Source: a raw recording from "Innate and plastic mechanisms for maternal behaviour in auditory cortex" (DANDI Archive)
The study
The authors image calcium in excitatory or inhibitory neurons of the auditory cortex of female mice while playing pure tones, pup distress calls and altered calls. They ask how much of the cortex's sensitivity to pup calls is innate, and how experience with pups and oxytocin shape it.

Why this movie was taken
It is one of many recordings, collected to compare cortical activity across sounds and stages of maternal experience. Mouse NV43 (C57BL/6) was a virgin co-housed with a mother and litter, tested for retrieval every 12 h and imaged here when she had just begun to retrieve pups. Pitch-shifted versions of a pup call were played; the session name suggests call 61f shifted by 6, 3 and 9 semitones (our reading). Sound times are not stored. One grey panel shows in vivo two-photon imaging of a calcium indicator (type not recorded) in excitatory neurons; cells brighten as calcium rises with firing. The clip has 232 frames, about 0.26 s apart (59.14 s), from raw frames 231-464 of 980. A 3-frame running mean (0.8 s) and slight spatial smoothing blur fast events; contrast is fixed. Motion and bleaching are uncorrected. Scale is not recorded; orientation may be rotated or mirrored. It was not chosen for its content and may be uneventful.

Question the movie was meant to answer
Do excitatory neurons change in brightness during the recording, which ones, when, and are any changes shared between cells?

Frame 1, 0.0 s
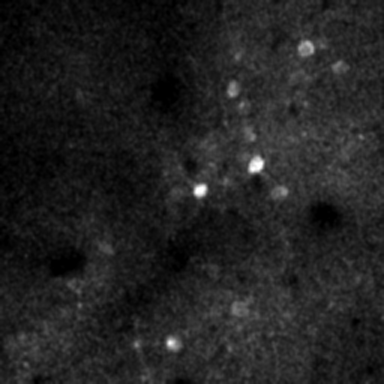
Excitatory neurons of the auditory cortex, in a virgin mouse that has just begun retrieving pups, carry a calcium indicator here among unlabelled or dim neighbours and blood vessels, which are probably the dark, signal-free gaps. When such a neuron fires, voltage-gated channels admit calcium, the indicator brightens within a fraction of a second, and the signal decays over roughly a second or more as calcium is pumped out. Pitch-shifted pup calls probe how tightly these cells are tuned to the natural call and whether pup experience broadens that tuning, but without sound times no response can be tied to a call.

At this moment only about a dozen somata stand out from the diffuse glow, which probably comes from dendrites, axons and out-of-focus cells. The cell near the upper edge shows a bright cytoplasmic ring around a dimmer nucleus, as expected of a healthy neuron whose indicator stays out of the nucleus. Two compact central somata, and a third in the lower part of the field, are much brighter, and the central pair look filled throughout. They could be firing, or they could be overexpressing indicator that has entered the nucleus; one frame cannot separate these. Most of the population is dim, consistent with the sparse firing known in superficial auditory cortex.

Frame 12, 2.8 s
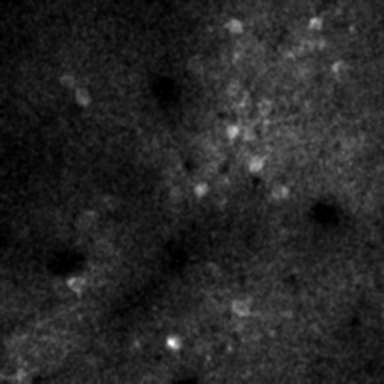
The central pair were firing before the clip began rather than only being overfilled with indicator: both fade steadily over the 2.8 s, as expected when spiking stops and pumps clear calcium, and the ringed cell near the upper edge also dims. This weakens the overexpression idea, though high indicator content could still add to their resting brightness.

Other neurons fire at staggered times. The bright lower soma peaks at about 0.5-1.0 s and then declines, while a cell beside the lower-left vessel and one in the upper left light up by 1.5 s.

Between 2.3 and 2.8 s, several previously dim cells brighten nearly together above and around the central pair, along with the surrounding neuropil. The vessels and persistent somata hold their places, which argues against a sideways shift. Shared synaptic input, perhaps sound-driven, probably recruited this group, but a spontaneous network event would look the same.

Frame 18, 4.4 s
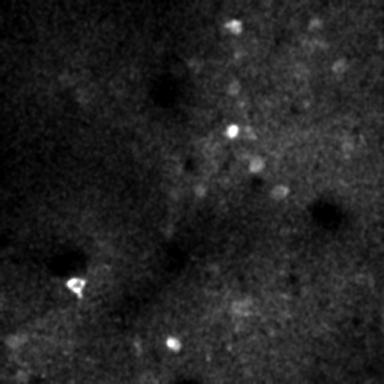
The shared event is now subsiding, leaving a few neurons strongly active. Neuropil and the dim cells around the central group are brightest at about 3.1-3.3 s, then fade by 4.4 s, as expected when a brief synaptic drive ends and calcium is cleared.

Within that event, one compact neuron just above the bright central pair climbs steeply between 2.8 and 3.3 s and stays bright, while two cells at the upper edge, distinct from the fading ringed cell below them, rise alongside it. Prolonged brightness probably reflects continued spiking or a large burst with slow indicator decay. Their overlap suggests common input, but does not show that they are connected.

The neuron beside the lower-left vessel fires later and separately, flaring between 3.8 and 4.4 s around a dark, indicator-free nucleus, when the neuropil is already falling. Fine processes, probably dendrites or axons, show briefly at the lower-left corner and near the central cell; calcium entry could reveal them, but so could a small focus shift, which might also contribute to the diffuse fading.

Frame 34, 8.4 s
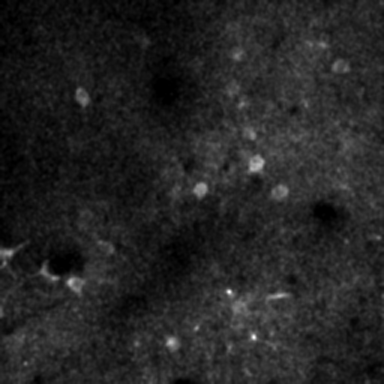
The neurons that dominated the earlier activity fall quiet one by one, and a different set becomes active. The compact neuron above the central pair loses half of its rise by about 5.1 s and nears its starting level by 8 s, and the upper-edge cells sink into the background by about 7 s, as expected when spiking stops and calcium is cleared. The neuron beside the lower-left vessel stays bright until about 5.6 s before fading, which suggests a longer burst. An upper-left neuron brightens by 6.4 s and stays up, apparently on its own.

Between 7.7 and 8.4 s, the two somata of the original central pair brighten, while branched processes appear along the lower-left vessel and bright points and a thin segment appear lower in the field. These are probably dendrites or axons filling with calcium: they brighten smoothly over about a second, and the surrounding tissue keeps its fine pattern. A small focus shift remains possible, but the tissue gives no clear sign of one.

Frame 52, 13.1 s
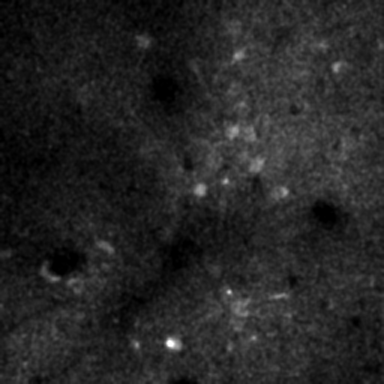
Individual neurons now fire strongly in turn rather than as one group. The left member of the original central pair flares by 9.2 s, with faint processes radiating from it, probably dendrites that calcium enters along with the soma. It then dims over about 2-3 s, as expected when spiking stops and calcium is cleared. Its partner rises only modestly and fades by 10.8 s, so any input they share does not drive them equally.

A neuron in the upper part of the field flares at 10.0 s and decays slowly, while the active upper-left neuron falls silent. The crescent beside the lower-left vessel flares again at about 11.3 s. By 13.1 s the persistent lower soma flares, and the cell above the central group, the same one that saturated at 3.3 s, brightens again with raised neuropil, so a second event of that kind is probably starting.

The processes along the lower-left vessel and the lower bright points and segment dim and return on partly different schedules. That independence favours separate calcium activity over a single shift of the tissue, although small local movement remains possible.

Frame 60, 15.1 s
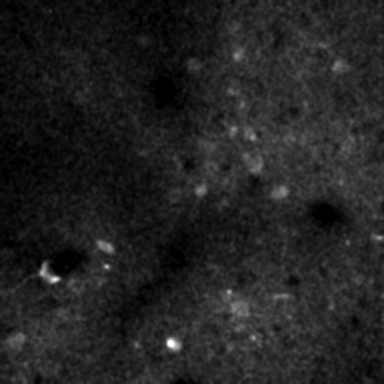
The shared event suspected at 13.1 s proves brief. The cell above the central group peaks near 13.3 s, then fades along with the neuropil by 14.8 s, as expected when a short input ends and calcium is cleared. The neuropil peak comes about 10 s after the one at 3.3 s, and a dim cell beside the upper vessel joins both. The persistent lower soma dips and rises again to a second peak near 14.6 s, so it probably fires more than one burst, outlasting that drive.

The lower bright points and thin segment fade together from about 12.3 s to a minimum near 14.2 s and then return. This smooth shared course fits calcium clearing and re-entering neurites, perhaps of one cell, better than a change of focus, because the tissue around them keeps its fine pattern. Streaks appear meanwhile in the lower-left corner and at the right edge, and a central soma takes on a broader outline; a slight shift in depth near 14 s could contribute there.

The crescent hugging the lower-left vessel dims and returns too, but ends much brighter than at 13.1 s, with a thin process leading away. Calcium entry into a neuron's soma or dendrite could explain this, as could a perivascular cell.

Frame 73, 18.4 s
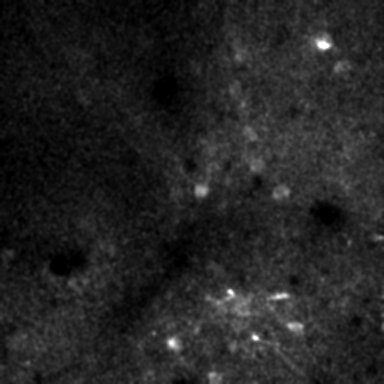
Activity passes from the structures around the lower-left vessel to an upper-right neuron and a lower cluster of processes. The perivascular crescent fades over about 2 s, along with its thin process and the oval body across the vessel, and all are nearly gone by 18.4 s. That smooth decline fits calcium clearance after a burst and weakens the idea of a steadily autofluorescent cell.

The upper-right neuron goes from faint to intense between 17.4 and 17.9 s and stays bright while its neighbour remains dim, so a cell-specific burst is likely. The left central soma is low until 16.9 s and jumps by 17.4 s; the soma to its right does not follow.

The tissue slides sideways by about a tenth of a soma's width from about 17.4 s, so the animal probably moved. Over the same second the lower points, segment, fine processes, a nearby compact body and a soma at the lower edge brighten together. They may be dendrites, axons and cells sharing a movement-linked calcium rise, but the movement makes refocusing a strong alternative there. The persistent lower soma dims to 17.6 s, then partly recovers.

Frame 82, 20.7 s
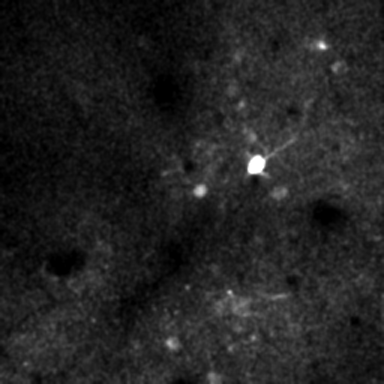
One excitatory neuron, just above the left and right central somata and one of the two bright cells at the start, fires a strong burst while its neighbours stay nearly steady. It was already faintly visible in the same place until 20.0 s, then becomes intense by 20.5 s and brighter still by 20.7 s, so calcium entry explains the jump better than refocusing. At 20.5 s its cytoplasm surrounds a dimmer nucleus; the nucleus is hidden at 20.7 s, probably because the signal saturates. A thin process leading up and right and a short one at its base light up with the soma, probably dendrites admitting calcium as spikes spread back into them. A short process to the left also appears, but its owner is unclear. The neuropil does not rise, so this looks cell-specific rather than a shared event.

Meanwhile the upper-right neuron and the lower cluster dim gradually, as expected from calcium clearance. The lower segment and upper point stay compact as they fade, which makes refocusing less necessary here, though small depth changes remain possible.

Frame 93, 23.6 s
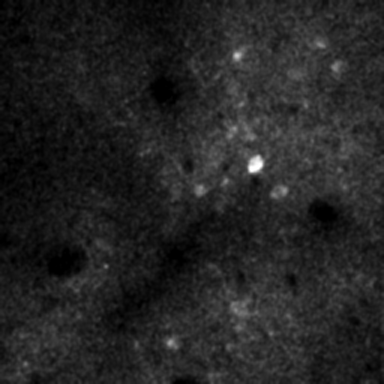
The strongly bursting neuron is recovering while a third shared event rises around it. By 23.6 s the cell above the central group, dim until 22.8 s, has nearly doubled its brightness, with neuropil rising across the upper and central field and a cell beside the upper vessel beginning to follow. This is the grouping seen at 3.3 and 13.3 s, again about 10 s after the last, so a regularly repeated input, perhaps sound, is likely.

The bursting neuron's thin processes lose signal before its soma. The long upper process and short basal one weaken by 21.8 s and are essentially gone by 22.5 s, while the soma stays saturated, then dims enough by 23.6 s to show uneven internal signal. Thin dendrites clear calcium faster because they have more membrane per volume, but saturation hides the early somatic decline.

Between these events, activity is local. A small compact structure between this neuron and the left central soma appears at 21.2 s, peaks around 22.3 s and fades by 23.6 s; its size suggests a neurite or the edge of a cell. An upper neuron brightens over the same second and remains active. The left central soma, upper-right neuron and lower segment continue to fade.

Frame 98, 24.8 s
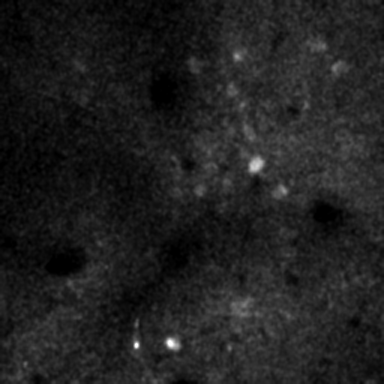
The third shared event ends and the persistent lower soma starts another burst while the neuron above the central pair keeps recovering. The cell above the central group and the neuropil fall back by about 24.6 s, as expected when a brief drive stops. The ringed cell beside the upper vessel brightens to about 24.1 s and then dims, slightly later than the others, as it did around 3.3 and 13.8 s; this repeat suggests that it belongs to the driven group.

The lower soma is slightly brighter by 24.3 s, then climbs steeply to near saturation by 24.8 s, as expected when renewed spiking brings in calcium. Beside it, a compact point that was barely visible at 23.6 s intensifies over the same period, and a thin process extending from it shows by 24.6 s. The point is much smaller than a soma, so it is probably a dendrite or axon cut where it crosses the plane. The near-matched timing could mean that it belongs to the lower soma or shares its input, but no link is visible.

The recovering neuron dims steadily, and the left central soma fades too, so the lower rise is local.

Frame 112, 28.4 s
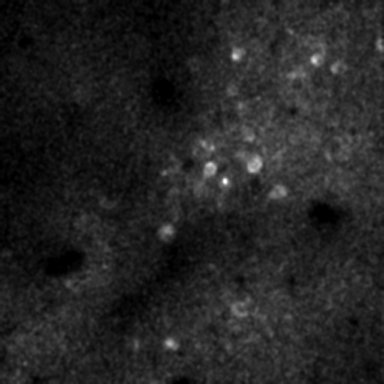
A new shared event is beginning among the central and upper-right neurons. Between 27.9 and 28.4 s, a ringed soma left of the strongly bursting neuron, a cluster just above it, an upper-right cell and a cell at the right edge brighten together with nearby neuropil. The compact structure that flashed at 21.8 s also reappears. Common synaptic input probably drives this, sound-evoked or spontaneous. The steady right central soma and stable vessels argue against a general brightness change or sideways motion, though a small depth shift could add to it.

Beforehand, activity was cell-specific. The bursting neuron fired again, interrupting its recovery: it brightened by 26.1 s, peaked near 26.6 s, then dimmed enough to show its nucleus by 28.4 s. The upper neuron flared by 26.6 s, overlapping this burst, and a soma at the edge of the central dark band emerged by 27.1 s. The lower soma and its neighbouring point faded from 24.8 s, the point more completely, consistent with faster clearance from a thin process.

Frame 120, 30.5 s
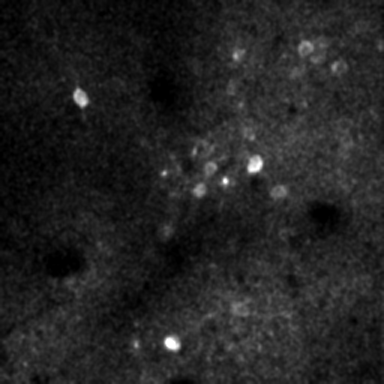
The shared event peaks near 28.7 s and breaks into staggered bursts from single neurons. The ringed soma, the upper-right cell and the neuropil fade from 29.2 s, as expected when a common drive ends. The neuron that burst at 20.5 and 26.6 s fires again, jumping to saturation by 29.2-29.4 s with a short basal process lit, probably a dendrite. Beside the fading upper-right cell, a neuron with a dark nucleus emerges at 29.2 s, peaks near 29.7 s and declines. A soma below the ringed one also rises. Neighbours recruited in sequence may differ in threshold or input.

Between 29.7 and 30.2 s, the persistent lower soma and a distant upper-left neuron flare almost together, the latter with short processes at both ends. Neuropil does not rise, so shared sparse input or coincidence could explain this. A small depth shift may sharpen the upper-left neuron, but the lower soma was already in view, so calcium entry best explains its jump.

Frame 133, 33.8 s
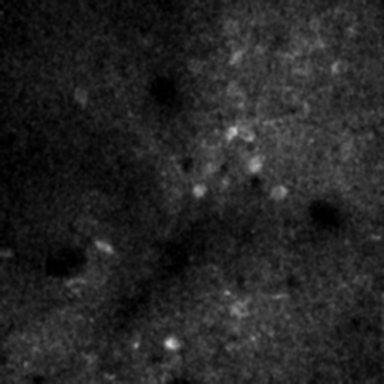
The neurons that burst at about 30 s fall silent and clear their calcium. The upper-left neuron fades smoothly, nearly to background. The repeatedly bursting neuron and the persistent lower soma leave saturation more slowly, while the compact structure near the central pair loses most of its signal by 31.5 s, as expected of a thin neurite. The point beside the lower soma follows that soma's flare by about half a second, rising from 30.2 s to a peak near 31.2 s. It also rose with the soma at 24.8 s, so a shared input or a physical link remains possible, though none is visible.

New activity is staggered: the left central soma flares at 31.5 s without its partner, then the oval body beside the lower-left vessel rises to about 32.0 s. The lower points and segment brighten together over about a second to a peak near 32.3 s, with a thin process, then fade. Their shared, smooth course and an otherwise stable tissue pattern make calcium entry into neurites more likely than a depth shift.

By 33.8 s, a cell above the central group and the upper-right neuropil brighten together, about 10 s after the previous such event, probably the start of a fourth.

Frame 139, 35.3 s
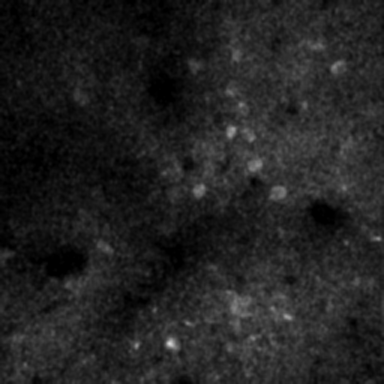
The shared event suspected at 33.8 s was already near its peak and now ends. Neuropil in the upper-right half stays raised to about 34.3 s and then falls. Two cells at the upper edge and the cell beside the upper vessel rise with it, as in the first event. The cell above the central group holds its brightness until about 34.6 s before dimming, with its ringed neighbour fading alongside it. A soma outlasting the neuropil fits calcium clearing more slowly from a cell body than from thin neurites, or a few extra spikes after the common drive stopped. The oval body beside the lower-left vessel also fades smoothly, whereas the persistent lower soma dims only slowly.

Fine structures are exchanged: the lower segment and its upper point finish a steady decline that began after 32.3 s, and by 35.1-35.3 s a different compact body below them and points at the right edge brighten. The gradual fading fits calcium clearance, and the new structures fit separate activity. The tissue may have moved briefly at the event's peak, but it keeps its fine pattern afterwards, so a lasting depth shift is not needed. The clearer rings in the right central soma and upper-right cell may show simply because the surrounding glow has fallen.

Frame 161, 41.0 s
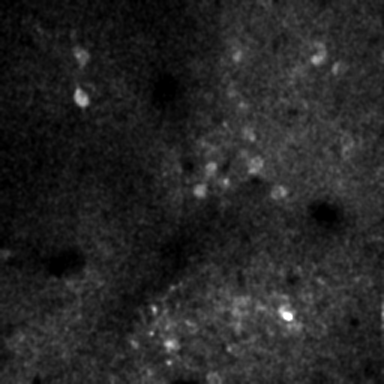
Bursts pass between neighbouring central neurons before several distant sites become active together. The left central soma climbs from 35.3 s to saturation by 37.1 s, then returns near its starting level by 39.2 s as calcium clears. Its right partner stays steady, so this burst is cell-specific. The ringed soma just above it flares from 38.1 s to a peak at 38.9 s, together with the nearby compact structure. These appear to be the same pair that brightened in the 28.4 s event, suggesting shared input or one being a neurite of the other, but no connection is visible.

Between 39.9 and 41.0 s, two upper-left somata brighten, the lower one strongly, alongside an upper-right cell, already rising, that also took part in the 28.4 s event. A compact body below the lower segment saturates at the same time; it is a different structure from the segment, which barely changes, and may be a thick dendrite or the edge of a soma. Common input is possible, but most central somata do not join.

The tissue slips by about a tenth of a soma's width just before, at 39.7-39.9 s, so animal movement may have accompanied this activity, and could help bring the lower points and fine processes into view. The somatic bursts are the stronger evidence of firing.

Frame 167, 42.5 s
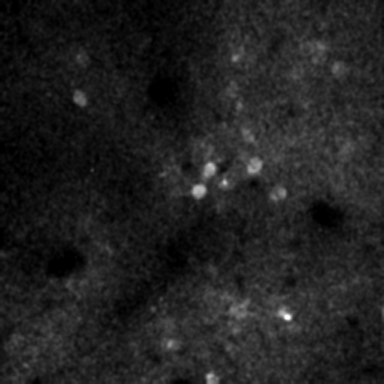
Activity returns from the distant sites to the central group, where neighbouring neurons fire in sequence. The repeatedly bursting neuron climbs by 41.2 s, peaks near 41.5 s as a bright cytoplasmic ring, then dims as calcium clears. While it declines, the soma to its left brightens from about 42.0 s, followed by the left central soma at 42.2-42.5 s; the right central soma stays nearly steady. Central neuropil does not clearly rise, so selective input or local relay is more likely than a broad drive, though no connection is visible.

The compact structure nearby sharpens only at 42.5 s, lagging the soma above it, which slightly weakens the idea that it is that cell's neurite. A soma at the lower edge also brightens by 42.0 s.

The upper-left pair and ringed upper-right cell fade smoothly, consistent with calcium clearance. The lower points, fine processes and surrounding neuropil fade together, so a small depth shift may contribute there.

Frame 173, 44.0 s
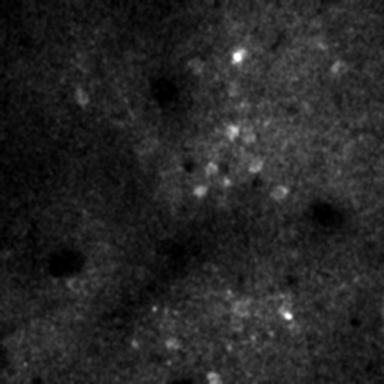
Activity leaves the central group and moves to the upper neuron that flared at about 21.8 and 26.6 s, while another shared event may be starting. The left central soma is brightest near 42.8 s, then fades along with the ringed soma above it, consistent with calcium clearance. The compact structure peaks only at about 43.0 s, when that upper soma is already dimming, which weakens the idea that it is its neurite, although the two rose together at 38.9 s.

The upper neuron begins rising around 43.0-43.3 s and is near saturation by 43.5-43.8 s. It was already visible in place and its neighbours stay dim, so a cell-specific burst best explains this.

From 43.8 s, the cell above the central group brightens with nearby neuropil, the same pairing seen near 3.3, 13.3, 23.6 and 34 s. The cell beside the upper vessel joins again, so this is one responding group. With five events about 10 s apart, a regularly timed input, probably the sounds, is more likely than spontaneous firing.

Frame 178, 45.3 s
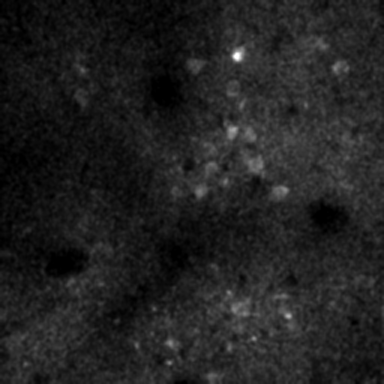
The fifth shared event was real but brief: the cell above the central group peaks near 44.3-44.5 s and dims clearly by 45.3 s, while the upper-right neuropil falls from about 44.8 s. As at 33.8 s, the soma slightly outlasts the neuropil, consistent with slower calcium clearance from a cell body. The cell beside the upper vessel more than doubles in brightness to a peak near 44.5-44.8 s, slightly later than the central cell, and then fades; it has followed the earlier events in the same order. It could receive the same drive later, or clear its calcium more slowly.

The upper neuron stays near saturation throughout, so it is probably still spiking or clearing a large calcium load, largely independent of that drive. The compact body below the lower segment and the lower-edge soma fade; the left central and ringed somata also dim.

A faint ringed cell shows below the upper neuron by 45.1 s, and the repeatedly bursting neuron takes on a broader outline. A slight depth shift at the event's peak could contribute, but the tissue soon regains its fine pattern, so the somatic fading is best read as calcium clearance.

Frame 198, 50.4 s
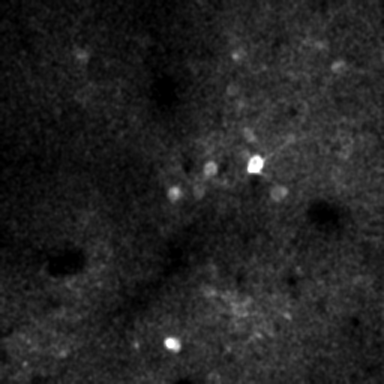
Single neurons again burst in turn, and at the end the repeatedly bursting neuron fires strongly. It stays moderate until 49.7 s, then reaches saturation by 50.4 s around a small dim nucleus. The thin process leading up and right lights up as it did at 20.7 s, which strengthens the view that it is this cell's dendrite. The ringed soma to its left also brightens, as it did after the 41.5 s burst, so the two may share input; neuropil does not rise, arguing against a broad drive.

Earlier, the persistent lower soma jumps from dim to near saturation by 47.1 s and stays bright, probably through sustained spiking; its low starting level argues against a permanently high resting signal. The soma left of the left central cell flares by 48.6 s, then slowly declines, while the upper neuron and the cell above the central group clear calcium.

The perivascular crescent appears only near 47.9 s and largely fades by 49.7 s, and lower processes show briefly at 46.1 s; neurite calcium or refocusing could explain both.

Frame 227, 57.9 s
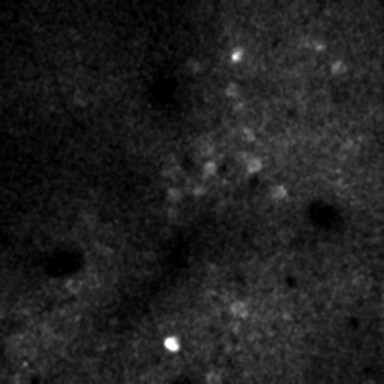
The repeatedly bursting neuron ends its burst and clears calcium while the upper neuron fires again. The upper neuron jumps from faint to near saturation by 51.2-51.7 s, fades until about 55.3 s, then partly rebounds at 56.6 s, suggesting a second, smaller burst. The bursting neuron loses its upper process by 51.7 s, but its soma leaves saturation only around 53 s and settles by 55.3 s, repeating the dendrite-before-soma recovery seen after 20.5 s. The soma left of the left central cell fades as well.

Around 54.3 s, a sixth shared event comes about 10 s after the fifth. The cell above the central group nearly doubles in brightness by 54.5 s, with neuropil, the ringed soma and, slightly later, the cell beside the upper vessel; the central cell and neuropil fade by 55.3 s. It is weaker than the first event, so the response size varies even though the timing repeats.

The persistent lower soma remains bright for more than 10 s after its 47.1 s jump. Its signal dips near 51.5 and 54.3 s and rises again each time, most strongly to 55.0 s, so renewed spiking is more likely than one slowly clearing burst. A ringed profile shows in the lower neuropil by 57.9 s without flaring.

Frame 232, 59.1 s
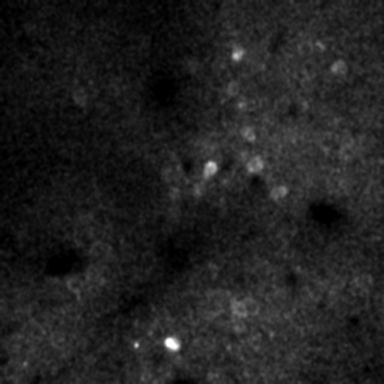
The clip ends with the ringed soma newly active again. This cell, between the repeatedly bursting neuron and the left central soma, brightens from 58.6 s and is clearly brighter by 59.1 s. Its neighbours stay nearly level, so a cell-specific calcium rise is likely. The upper neuron dims gradually, consistent with calcium clearance.

Several somata in the central and upper-right groups show as rings around dimmer nuclei without flaring, and faint ringed profiles emerge in the lower neuropil and upper left. A slight depth shift could contribute, but the central tissue keeps its fine pattern, so it is unlikely to explain the ringed soma's rise.

The persistent lower soma stays saturated, so it is probably still spiking. A compact point beside it appears only from 58.6 s, more than 10 s after that soma's jump, giving little support for it being that cell's neurite; independent calcium entry could reveal it.

Across the clip, single-cell bursts dominate. One group of cells and the neuropil nevertheless brighten together six times, about every 10.2 s; that regularity suggests responses to repeated sounds, but without sound times they cannot be tied to a particular call.

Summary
Spikes admit calcium into excitatory neurons of the auditory cortex and brighten their indicator; pumps then clear it, so each flare reports recent firing. Most neurons stay dim while a few burst in turn, in keeping with sparse coding of sounds in awake rat auditory cortex (PMC2214813). The repeatedly bursting central neuron is active at 0 s and fires again near 20.5, 26.6, 29.4, 41.5 and 50.4 s. At 20.5 and 50.4 s a thin process, probably its dendrite, lights up and loses signal before the soma. Its left central neighbour bursts at other times, including 9.2, 31.5, 37.1 and 42.5 s. The lower soma flares repeatedly, then stays bright from 47.1 s to the end. Against this staggered firing, neuropil, the cell above the central group and a cell beside the upper vessel brighten together six times, near 3.3, 13.4, 23.7, 34, 44.3 and 54.4 s, about 10.2 s apart. A different set of central and upper-right cells shares one event at 28.7 s, off that cycle. The tissue slips sideways briefly near 17.4-18.9 s; no lasting depth shift was found, so most fine processes that come and go probably report calcium, though brief focus changes remain possible.

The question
Largely answered for brightness changes. Excitatory neurons clearly change brightness. The repeatedly bursting neuron and left central soma are bright at 0.0 s and dimmer at 15.1 s; the ringed soma between them is active at 28.4, 42.5 and 59.1 s; the lower soma is dim at 42.5 s and saturated at 59.1 s. The right central soma stays nearly steady. Most bursts are cell-specific, but some changes are shared: the cell above the central group, the vessel-side cell and neuropil rise together every 10.2 s, and central and upper-right cells rise with neuropil at 27.9-28.7 s. The regular timing points to sound responses, but without sound times the movie cannot show which call drove them or any effect of pup experience.

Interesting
1. The six shared events keep a period of 40 imaging frames. The population signal peaks at nearly the same point of that cycle in a sister recording of this field and in a recording from another mouse given pitch-shifted calls, so sound playback is the likely cause. A third mouse given pitch-shifted calls, and this mouse's baseline session with tempo-altered calls, show no clear lock. The responses also vary in size, perhaps with pitch shift. Confidence in the regularity is high, in sound as its cause moderate. Align all 980 frames to sound, pupil and movement records.

2. The lower soma's bright state lasts at least 12 s, with dips near 51.5 and 54.3 s followed by renewed rises. It probably spikes repeatedly, but slow calcium clearance could contribute; its low level before 47 s argues against a cell permanently filled with bright indicator. Confidence in prolonged elevation is high, in its cause moderate. Record without saturation, with targeted electrophysiology, and follow the cell across days.

3. A crescent with a thin process hugs the lower-left vessel and flares four times, near 8.2, 11.3, 15.1 and 47.9 s, fading over about 2 s each time. Those transients suggest calcium in a neurite or soma pressed against the vessel, but a perivascular cell is not excluded. Confidence in its identity is low. Use volumetric imaging with vessel and cell-type markers.

